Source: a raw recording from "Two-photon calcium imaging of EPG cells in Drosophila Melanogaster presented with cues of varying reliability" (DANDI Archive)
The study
The authors image EPG (head-direction) neurons in head-fixed adult Drosophila walking on an air-supported ball, and ask how the reliability of direction cues shapes the head-direction signal, and how cues are combined and learned.

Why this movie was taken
It is one of many recordings with a stripe, wind or both as cues. Here wind is the only direction cue, in closed loop (it moves with the fly's own turns), before a block pairing stripe and wind. Female fly 35, 60D05/GCaMP7f; GCaMP7f brightens with calcium, a proxy for activity. The protocerebral bridge runs across the frame; each half maps the full circle of directions. Top: fluorescence, mean of 12 planes, so depth is lost. Bottom: rise above each pixel's 20th percentile in this clip, more smoothed; leftover brain movement also shows there. 183 frames, 0 to 59.49 s, about 0.33 s apart, each averaging 3 volumes; in-plane motion corrected, bleaching not. Scale not recorded; view may be mirrored. The clip has the most turning of three random stretches. Ball heading, sampled every 1.5 s, lies between about -43 and 70 degrees except 148 at 16.5 s, -129 at 57 s and -162 at 58.5 s; it is nearly constant at 18-24 s.

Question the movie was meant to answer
Where along the bridge is EPG activity, and does its position or brightness change as the fly turns with only wind as a cue?

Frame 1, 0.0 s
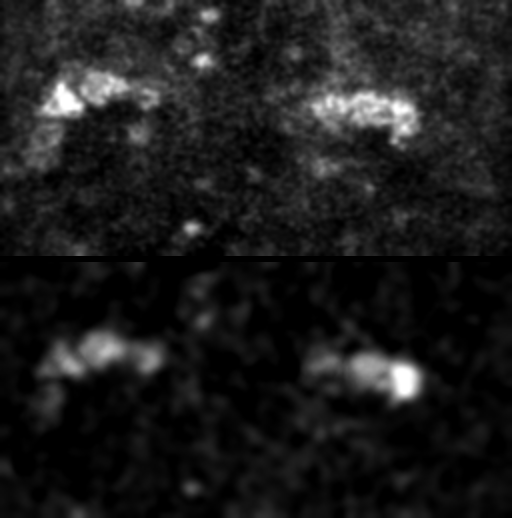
EPG neurons carry the fly's sense of direction. From other work, each has dendrites in one wedge of the ellipsoid body and an axon in one glomerulus of the bridge. Local excitation and broad inhibition keep one group of neighbouring directions active, the "bump". The bridge holds two copies, one per half, each sampled at about 45° per glomerulus (PMC9477501). When the fly turns, PEN neurons shift the bump around the ring (PMC5440168), and both copies should slide the same way along the bridge, wrapping at the ends. Inhibitory ring neurons deliver sensory cues, including wind sensed by the antennae, that anchor the bump. The offset between bump and heading is arbitrary, so displacement is what matters. With wind alone, the test is whether the bump stays compact and tracks turning.

At the start EPG activity is already structured: GCaMP7f is high in about three neighbouring glomeruli in each half. The left group lies in the lateral part of its half; the right group lies in the medial and middle part of its own. Another recording of this fly shows the right half continuing well beyond this group, so its lateral arm is silent here, as are the medial left glomeruli. The two groups sit about eight glomeruli apart, as two copies of one bump should. The rise is strongest in the right copy's most lateral glomerulus but more even on the left. The brightest left glomerulus in raw fluorescence rises only moderately, so part of its signal is probably high baseline or expression. Isolated spots off the bridge are probably other neurites or somata.

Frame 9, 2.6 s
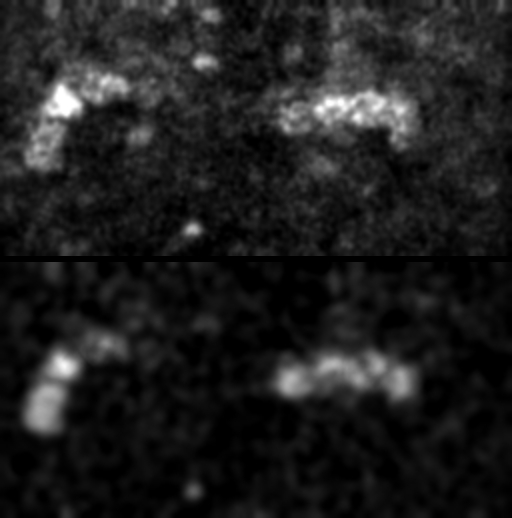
The EPG bump moved one way and then swung back, with both copies moving together. By 1.6 s it had slipped medially on the left and laterally on the right and become compact, in about two glomeruli per half, when sampled heading was -39 degrees. Over the next second both copies slid the other way: the left copy moved laterally, recruiting the outer glomerulus as its medial one went quiet, while the right copy spread medially into a previously dim glomerulus. Matched displacement is what one rotating bump predicts; bleaching or a general change in excitability would not produce it. The shift is roughly one to two glomeruli, with most of it between 2.3 and 2.6 s.

Sampled heading swings from -39 degrees at 1.5 s to 54 at 3.0 s, so the large shift coincides with a real turn, probably acting through PEN input. Wind moves with that turn, so it could also contribute. The right copy is now broad, its lateral end still active but weaker. Calcium that has not yet decayed, plus averaging over three volumes, probably contributes, though a truly wider bump is possible.

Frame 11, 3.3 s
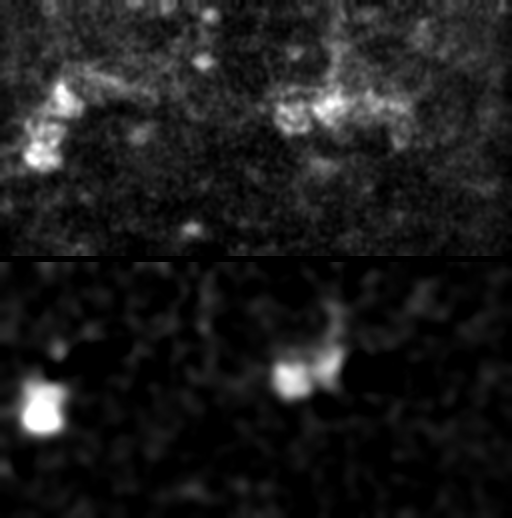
The EPG bump finished its move and sharpened. GCaMP7f keeps rising in the outermost left glomerulus while its medial neighbours fall quiet; on the right, the lateral end fades first, by 2.9 s, leaving activity in two medial glomeruli at 3.3 s. Both copies again travelled the same way, roughly one more glomerulus, so this continues the earlier rotation. Since 1.6 s the bump has moved about 130°, against a sampled heading change of 93 degrees between 1.5 and 3.0 s. Direction and timing fit tracking, although heading between samples is unknown and the bump may have overshot.

The right copy's narrowing supports the idea that its earlier breadth was mostly a transition, with old calcium decaying while new neurons were recruited. Broad inhibition probably silences the glomeruli left behind. The inner left glomerulus stays bright in raw fluorescence yet shows almost no rise, strengthening the case for high baseline or expression there.

A process above the right copy also appears and the inner left glomerulus changes texture, so slight movement in depth may exaggerate the contrast.

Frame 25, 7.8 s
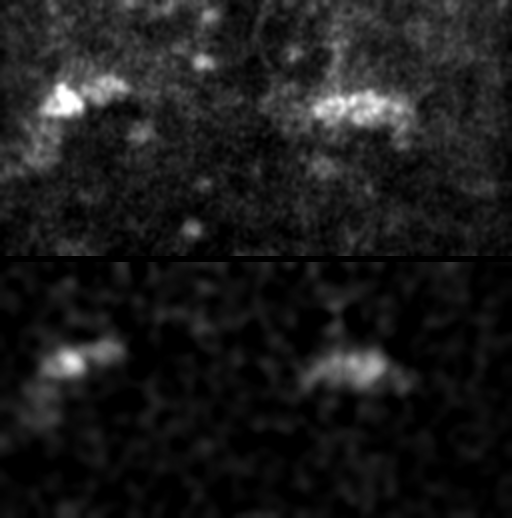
The EPG bump held its new position for about four seconds, then swung back, following the fly's heading. From 3.3 to 7.2 s GCaMP7f stayed high in the outer left glomeruli and the two medial right ones, while sampled heading stayed between 54 and 43 degrees from 3.0 to 6.0 s. The bump's strength varied, dipping at 3.9 s and again by 7.2 s. Persistence is expected if recurrent excitation holds the bump while the fly keeps a steady direction, though steady wind input could hold it too.

Between 7.2 and 7.8 s the left copy moved medially and the right copy laterally, reversing the earlier rotation by roughly one to two glomeruli. Heading has fallen to -4 degrees by 7.5 s, a turn of about 47 degrees since 6.0 s, so PEN input from an opposite turn is the likely driver. Weak signal in the glomeruli left behind is probably decaying calcium, and averaging during the move may contribute to the broader, dimmer peaks.

The inner left glomerulus now rises clearly, so it takes part in the bump; its high baseline is not its whole signal.

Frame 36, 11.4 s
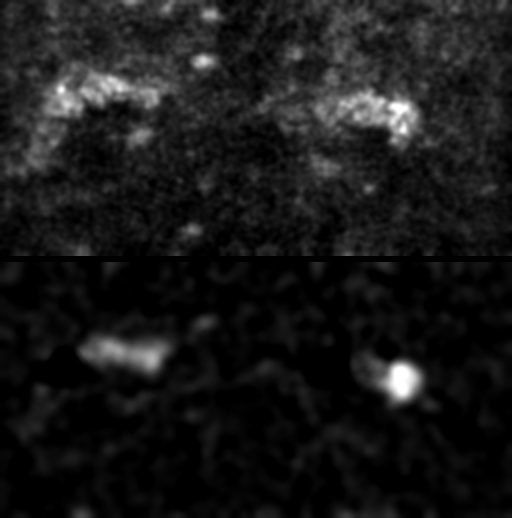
The EPG bump wavered for about three seconds, then made a fast step that the fly's sampled heading does not explain. From 7.8 to 10.8 s it stayed broad and fairly weak; the right copy's lateral glomerulus joined by 9.2 s while more medial ones remained active. Weak competition between neighbouring EPG groups could cause this, as could small heading changes between samples.

Between 10.8 and 11.4 s the left copy moved medially, recruiting a quiet glomerulus, while the right collapsed onto its lateral glomerulus, now strongly active. This is a matched shift of one to two glomeruli, yet sampled heading stays between 11 and 16 degrees from 9.0 to 12.0 s. The bump's offset from heading therefore probably changed, as a loosely anchored bump might drift; a brief turn between samples is the alternative. Inhibition probably silences the groups left behind. The right-hand peak's extra strength is not matched on the left, so it is not clearly a gain in the whole bump.

The inner left glomerulus now dims even in raw fluorescence, falling below its baseline, so its earlier brightness was partly sustained activity that the percentile baseline hid, not only high expression.

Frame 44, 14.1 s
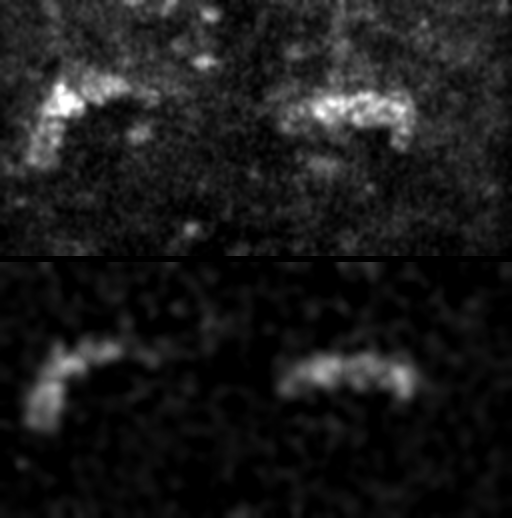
The EPG bump faded in place, then rotated back and spread. From 11.4 to 12.7 s both copies held position while GCaMP7f fell overall in the right copy's lateral glomerulus and the medial left ones. Weakening drive or adaptation could explain this; bleaching cannot, since signal soon rose elsewhere.

From 12.7 s the left copy moved laterally, first into the inner left glomerulus and by 14.1 s into the outer one, while the right copy recruited progressively more medial glomeruli. This matched shift, about 70°, undoes the step at 11 s. Sampled heading stays at 14-18 degrees from 12.0 to 13.5 s, so much of this departure and return seems to happen without a lasting turn. A drifting bump pulled back by wind would look like this, as would a brief excursion of the fly that the samples missed.

Unlike after 2.6 s, the bump has not yet sharpened: the right copy spans about four glomeruli at similar strength. Its lateral end is slightly stronger at 14.1 s than at 13.7 s, so decaying calcium alone is an unlikely explanation. Inhibition may be confining the bump less tightly, or activity may be shifting back and forth within the averaging time; wind alone may be a loose anchor here.

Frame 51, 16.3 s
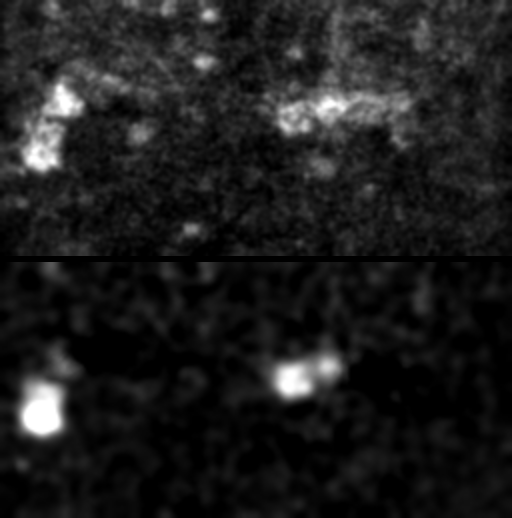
The EPG bump briefly slipped back, then made one of its largest swings so far as the fly made a large turn. By 15.0 s the outer left glomeruli had gone quiet and the right copy had shrunk onto its lateral end, so the breadth at 14.1 s was probably a bump wavering between positions rather than a lasting loss of confinement. Heading had fallen from 18 to -7 degrees, which fits the direction of this slip.

From 15.0 s both copies reversed, broadening at 15.7 s. By 16.3 s GCaMP7f was concentrated in the outermost left glomeruli and the two medial right ones, about two to three glomeruli away, or 90-135°. Heading rises from -7 to 148 degrees between the 15.0 and 16.5 s samples. The bump thus moved the same way as for earlier turns of this sign, but probably a little less than the full 155 degrees: the left copy stopped at its lateral end without wrapping to the medial side.

The outermost left peak also became the strongest yet, while glomeruli left behind fell to or below baseline. PEN drive during fast turning, plus broad inhibition, could explain this; a stronger wind cue is an alternative.

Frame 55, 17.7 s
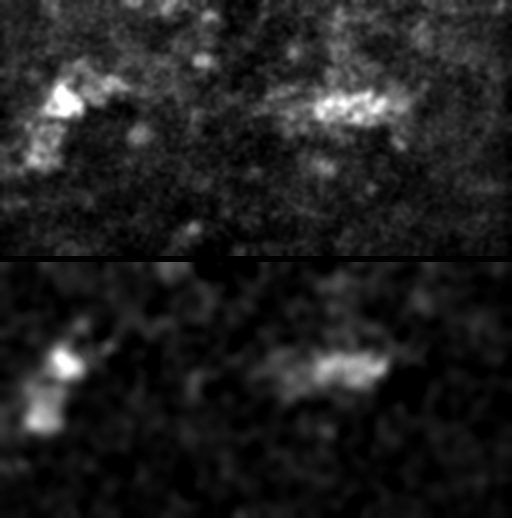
The EPG bump held at its new position for about a second, then began to swing back as the fly turned back. From 16.3 to 17.3 s GCaMP7f stayed high in the outermost left glomeruli and the two medial right ones, while neighbouring glomeruli left behind sank further below baseline at 16.7-17.0 s. Stronger broad inhibition from a strong bump could explain that, though a drop from earlier sustained activity contributes.

The suppression eased by 17.3 s. By 17.7 s the left peak had moved medially to the inner left glomerulus, and the right copy had spread laterally, a matched shift of roughly one to two glomeruli. Heading falls from 148 to 6 degrees between the 16.5 and 18.0 s samples, so the out-and-back bump movement parallels an out-and-back turn in both direction and timing. This strengthens the case for tracking, but self-motion through PEN neurons could produce it without wind.

The vacated left glomeruli still glow moderately, probably from decaying calcium, and the outermost left and medial right glomeruli are weaker.

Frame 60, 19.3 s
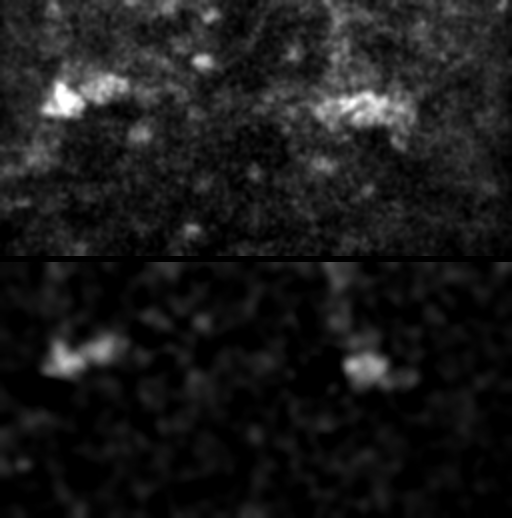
The EPG bump finished swinging back, then settled as the fly's heading steadied. By 18.0 s the left copy had recruited the glomerulus medial to the inner left one, while the right copy's peak had moved laterally. From then on the main peaks shifted little, and ball heading is nearly constant from 18 s. A bump that stops when turning stops supports tracking, although recurrent excitation could hold it without wind.

The tails cleared more slowly than the peaks moved. GCaMP7f in the outermost left glomeruli faded over about 1.3 s, ending below baseline, and the right copy lost its medial end, leaving one strong glomerulus with a weak lateral neighbour. This supports the earlier reading of residual calcium, probably cleared while inhibition kept those neurons silent.

The inner left glomerulus also weakened, drawing level with its medial neighbour. This could be a small further drift, adaptation, or lower drive if the fly slowed, but its walking speed is not given.

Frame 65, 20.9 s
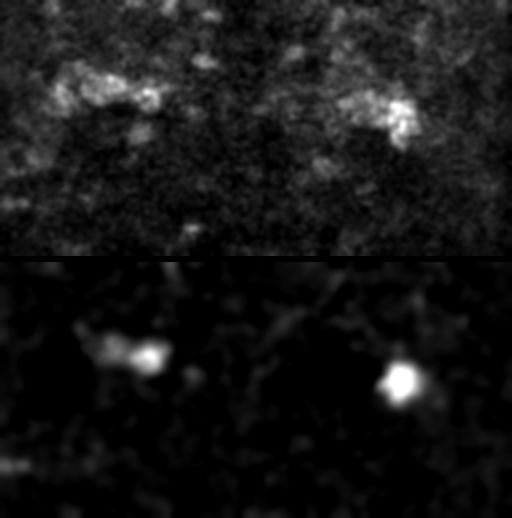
The EPG bump rotated again although the fly's sampled heading stayed at -6 degrees, so its offset from heading probably changed. GCaMP7f first weakened and spread over two right glomeruli by 19.9 s. By 20.3 s the right copy had jumped to its lateral glomerulus, while the left copy recruited a previously quiet, more medial one, which dominates by 20.9 s. The inner left glomerulus faded to baseline or below. The matched shift is about one to two glomeruli, roughly 65°, to the same place the bump visited at 11.4 s, also under a steady heading.

The bump followed the large turns before this, so this looks like a lapse in anchoring rather than an absence of tracking. Drift under a loose wind anchor is possible, as is a late wind correction of error left by the large excursion. A brief turn between samples could start the move but not explain a lasting shift. Several spots off the bridge also begin to dim from about 20.5 s, so the brain probably moved slightly; that could alter brightness but would not readily move both copies in step.

The right copy's lateral glomerulus then brightened strongly, consistent with recurrent excitation and inhibition re-forming a compact bump. Total bridge signal is nevertheless low, so this is not a gain in the whole bump.

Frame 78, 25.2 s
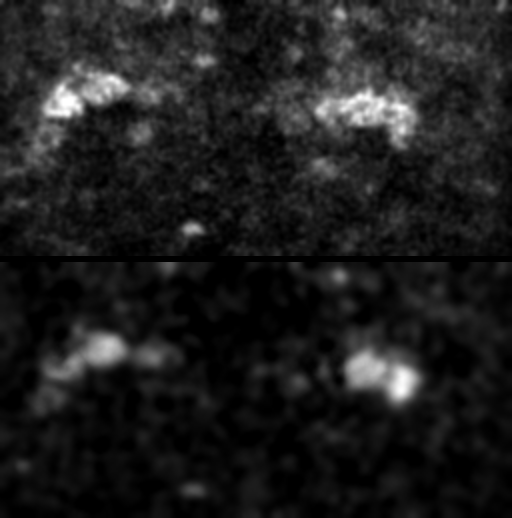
The EPG bump kept its new offset for about three seconds while sampled heading stayed nearly constant, then broadened and began rotating back. Until 23.9 s the same glomeruli stayed active, medial in the left copy and lateral in the right one, but GCaMP7f fell unevenly, with a dip at 22.2 s. Recurrent excitation or steady wind could hold this position; weaker drive or adaptation could explain the fading, and off-bridge spots stay dim too, so brain movement may contribute.

By 24.5 s the left copy had spread laterally and the right copy had recruited its medial neighbour, a matched shift of about one glomerulus. Heading rises from -1 to 30 degrees between the 24.0 and 25.5 s samples, in the sense that moved the bump this way before, so a turn through PEN input is the probable driver.

By 25.2 s both copies are stronger. The right copy's lateral glomerulus has brightened again, so residual calcium alone cannot explain the width; the bump is probably less confined or wavering. Raw fluorescence also recovers in the outer left and more medial right glomeruli, previously below baseline, so the rise signal understates the breadth.

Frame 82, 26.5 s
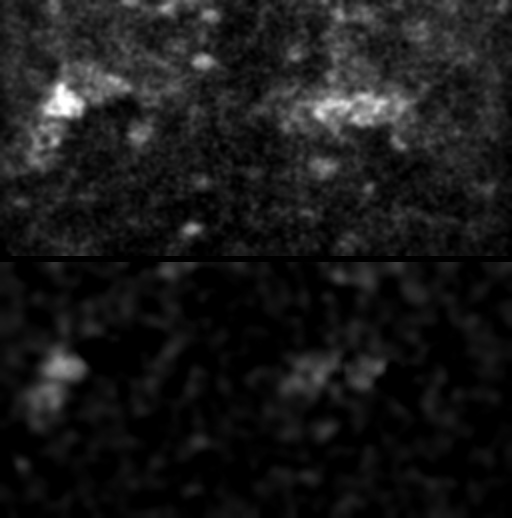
The EPG bump completed the rotation begun by 24.5 s, then weakened. In the first third of a second, GCaMP7f rose in the inner and outer left glomeruli, while the right copy lost much of its lateral peak and recruited more medial glomeruli. By 26.5 s the medial left glomerulus and the right copy's lateral one show almost no rise, so the matched shift is one to two glomeruli. PEN input from a turn is the probable driver, since heading rose to 30 degrees by 25.5 s. The shift also brings the bump back near its usual offset, so wind may have helped correct the earlier drift.

Unlike after 2.6 s, the bump narrowed without strengthening. The right copy spanned about four glomeruli at 25.8-26.1 s, then both copies dimmed, the right more. Heading is again 30 degrees at 27.0 s, so the dimming coincides with little net turning. Weaker drive when the fly stops turning, or looser confinement under wind alone, could explain it; bleaching is too slow. The right medial glomeruli remain bright in raw fluorescence, so the rise signal probably understates their activity.

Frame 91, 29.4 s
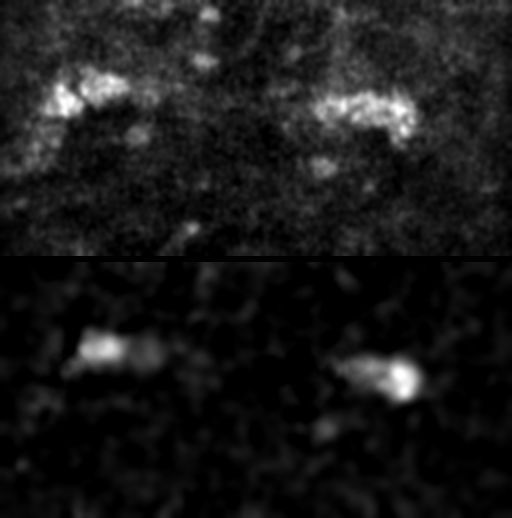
The EPG bump nearly faded out, then re-formed strongly and rotated back. By 27.5 s GCaMP7f showed almost no rise on the right and only a weak one in the outer left glomeruli, though raw fluorescence persisted in both halves, so activity had probably become weak and spread out rather than stopped.

By 28.1 s both copies had returned together, in the inner left glomerulus with its medial neighbour and in one right glomerulus nearer the copy's lateral end. Over the next 1.3 s the left copy moved medially, just recruiting a further glomerulus, while the right copy moved onto its lateral end. The whole matched shift is about one and a half to two glomeruli, roughly 70-90°. Heading goes from 30 to -15 degrees between the 27.0 and 28.5 s samples and reaches -21 at 30.0 s, so direction and timing fit a turn.

The shared recovery rules out bleaching and suggests a bump-wide change in gain. In other work bump strength rises with turning speed (PMC5440168). The fade falls where net sampled heading is flat and the recovery where it changes, so a pause followed by a turn with PEN drive is plausible; a wind cue re-engaging the bump is an alternative. Walking speed is not given.

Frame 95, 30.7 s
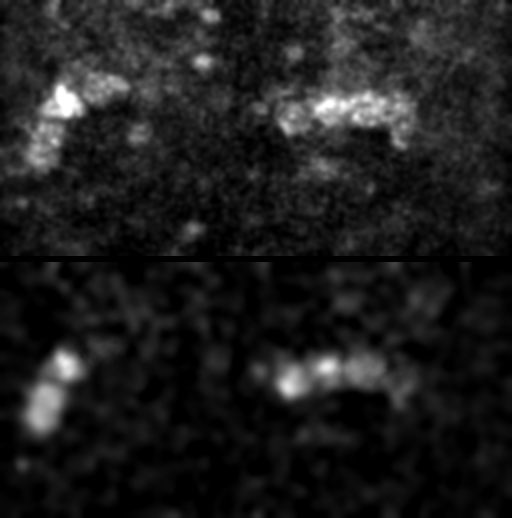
The EPG bump held for about a second, then swung back abruptly as the fly turned. Until 30.4 s both copies kept their glomeruli; the left copy involved its medial neighbour more, while GCaMP7f peaked in the right copy's lateral glomerulus, so this change was at most a small further drift. Sampled heading was also steady, at -15 and -21 degrees.

By 30.7 s, one frame later, the left copy had moved laterally into the inner and outer left glomeruli, and the right copy had jumped to its medial ones. The matched shift is two to three glomeruli, roughly 90-135° in about a third of a second. Strong PEN drive could move it that fast. Heading goes from -21 to 32 degrees between the 30.0 and 31.5 s samples, so the direction fits, but the net change of 53 degrees is smaller than the shift. The fly may have turned further and come back between samples, or the bump overshot.

The right copy trails laterally, probably partly from decaying calcium. However, its former peak fell faster than the tails after 17.7 s, so slight movement in depth may exaggerate the drop.

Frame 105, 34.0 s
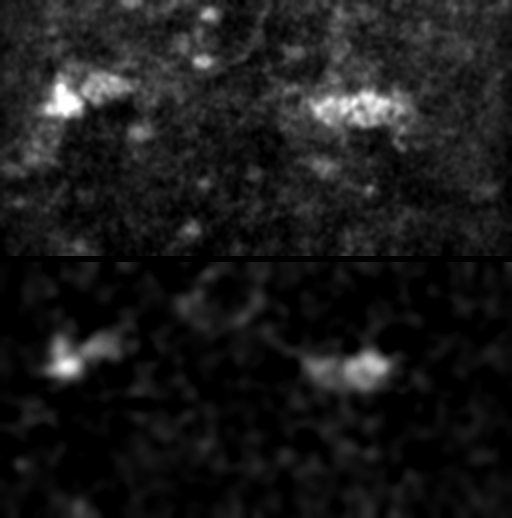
The EPG bump completed the swing begun at 30.7 s but could not hold it. At 31.1 s it was briefly compact, strong in the outer left and two medial right glomeruli, with the right copy's lateral glomeruli almost silent, so the lateral tail of the last frame was mostly transit. At 31.4 s the left medial neighbour and the right copy's lateral end rose again while GCaMP7f stayed strong in the outer left glomeruli. This second spread is new activity rather than decaying calcium; activity was probably split or moving between two positions within the averaging time.

By 31.7 s the left copy had shifted medially and the right copy had concentrated on its middle glomeruli, a matched return of about one glomerulus. Heading falls from 32 to 13 degrees between 31.5 and 33.0 s, in the matching sense. Both copies then weakened, most by 33.3 s, with lingering outer left signal, while sampled heading stayed near 12 degrees.

By 34.0 s the inner left and a right glomerulus nearer the copy's lateral end brightened together, while the outer left fell to baseline. Recurrent excitation and inhibition, with renewed turning or wind drive, could explain this second fade and recovery. A process newly visible between the halves suggests movement in depth, which may exaggerate the sharpening.

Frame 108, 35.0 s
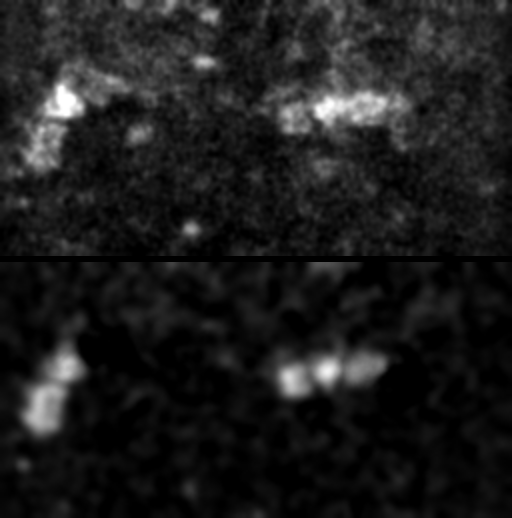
The EPG bump slipped slightly onward, then reversed and rotated back within about two-thirds of a second. At 34.3 s GCaMP7f shifted toward the left medial neighbour, while the right copy narrowed to the glomerulus nearer its lateral end.

By 34.6 s the outer left glomerulus and more medial right ones had joined. By 35.0 s the left copy occupied the outer and inner glomeruli, and the right copy included a previously quiet medial one. This is a matched shift of about one to two glomeruli. Heading rises from 12 to 36 degrees between the 34.5 and 36.0 s samples, so a turn acting through PEN input is the probable driver, although the shift looks larger than that net change. Slight movement in depth would not readily recruit both copies in the same direction.

The left medial neighbour and the right copy's lateral glomerulus fell below baseline, so inhibition probably still confines the bump. The right copy nevertheless spans three glomeruli. Its trailing one is now the weakest, consistent with decaying calcium, although a bump still in transit or wavering under wind alone would look similar.

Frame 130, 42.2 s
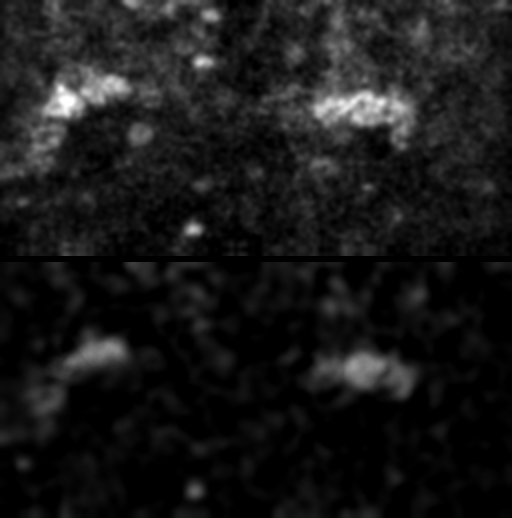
The EPG bump completed the rotation, briefly split, re-formed, then swung back, largely following the fly's heading. By 35.3-36.3 s GCaMP7f was concentrated in the outer left and medial right glomeruli, so the breadth at 35.0 s was mostly transit.

From 36.6 to 37.3 s a second peak appeared in both halves, in the left medial neighbour and the right copy's lateral glomerulus, with weaker activity between old and new peaks. The matched pairs suggest EPG groups about two to three glomeruli apart competing, perhaps under ambiguous wind input. Heading falls from 36 to 8 degrees between 36.0 and 37.5 s, so a rapid turn blurred by averaging and calcium decay could look similar.

By 37.6 s the gap between the peaks had filled, and by 38.6 s the original position had won. At 39.2-39.9 s it was very strong, with the right copy's lateral glomeruli suppressed, as heading reached 70 degrees at 39.0 s. Recurrent excitation and inhibition, with turn-related drive, could explain this.

Between 39.9 and 42.2 s the left copy moved medially and the right laterally, by about two glomeruli, while heading fell to 24 and then 11 degrees. PEN input is the probable driver. The bump is now weaker and broader; the faint outer left signal is probably residual calcium, though weak ongoing activity is possible.

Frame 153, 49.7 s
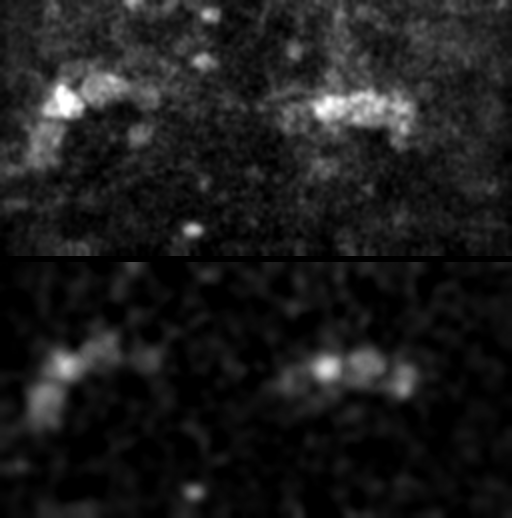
The EPG bump faded, jumped between distant positions, nearly vanished, re-formed near where it began, then spread. After weak activity at 42.8 s, GCaMP7f rose by 43.5 s in the outermost left and a far-medial right glomerulus, a matched shift of about two glomeruli. Heading rises from 11 to 48 degrees between 42.0 and 43.5 s, so this shift fits a turn.

A second peak in the right copy's lateral glomerulus was present throughout. It gained, with a medial left partner, as the first pair faded, and dominated by 44.5-44.8 s, about three glomeruli back. The glomeruli between stayed near or below baseline, so activity changed over rather than slid. Heading meanwhile moved only from 48 to 56 degrees, so this departs clearly from tracking: competing EPG groups under a loose anchor are plausible while the bump is weak.

By 45.4 s almost no rise remained. At 46.1 s both copies returned in the inner left and middle right glomeruli as heading fell toward 19, and recurrent excitation and inhibition probably rebuilt the bump. At 49.0 s it leaned medially on the left and laterally on the right, then by 49.7 s swung the other way as heading rose from 4 to 20 degrees. Both copies now span about four glomeruli, so confinement is probably looser.

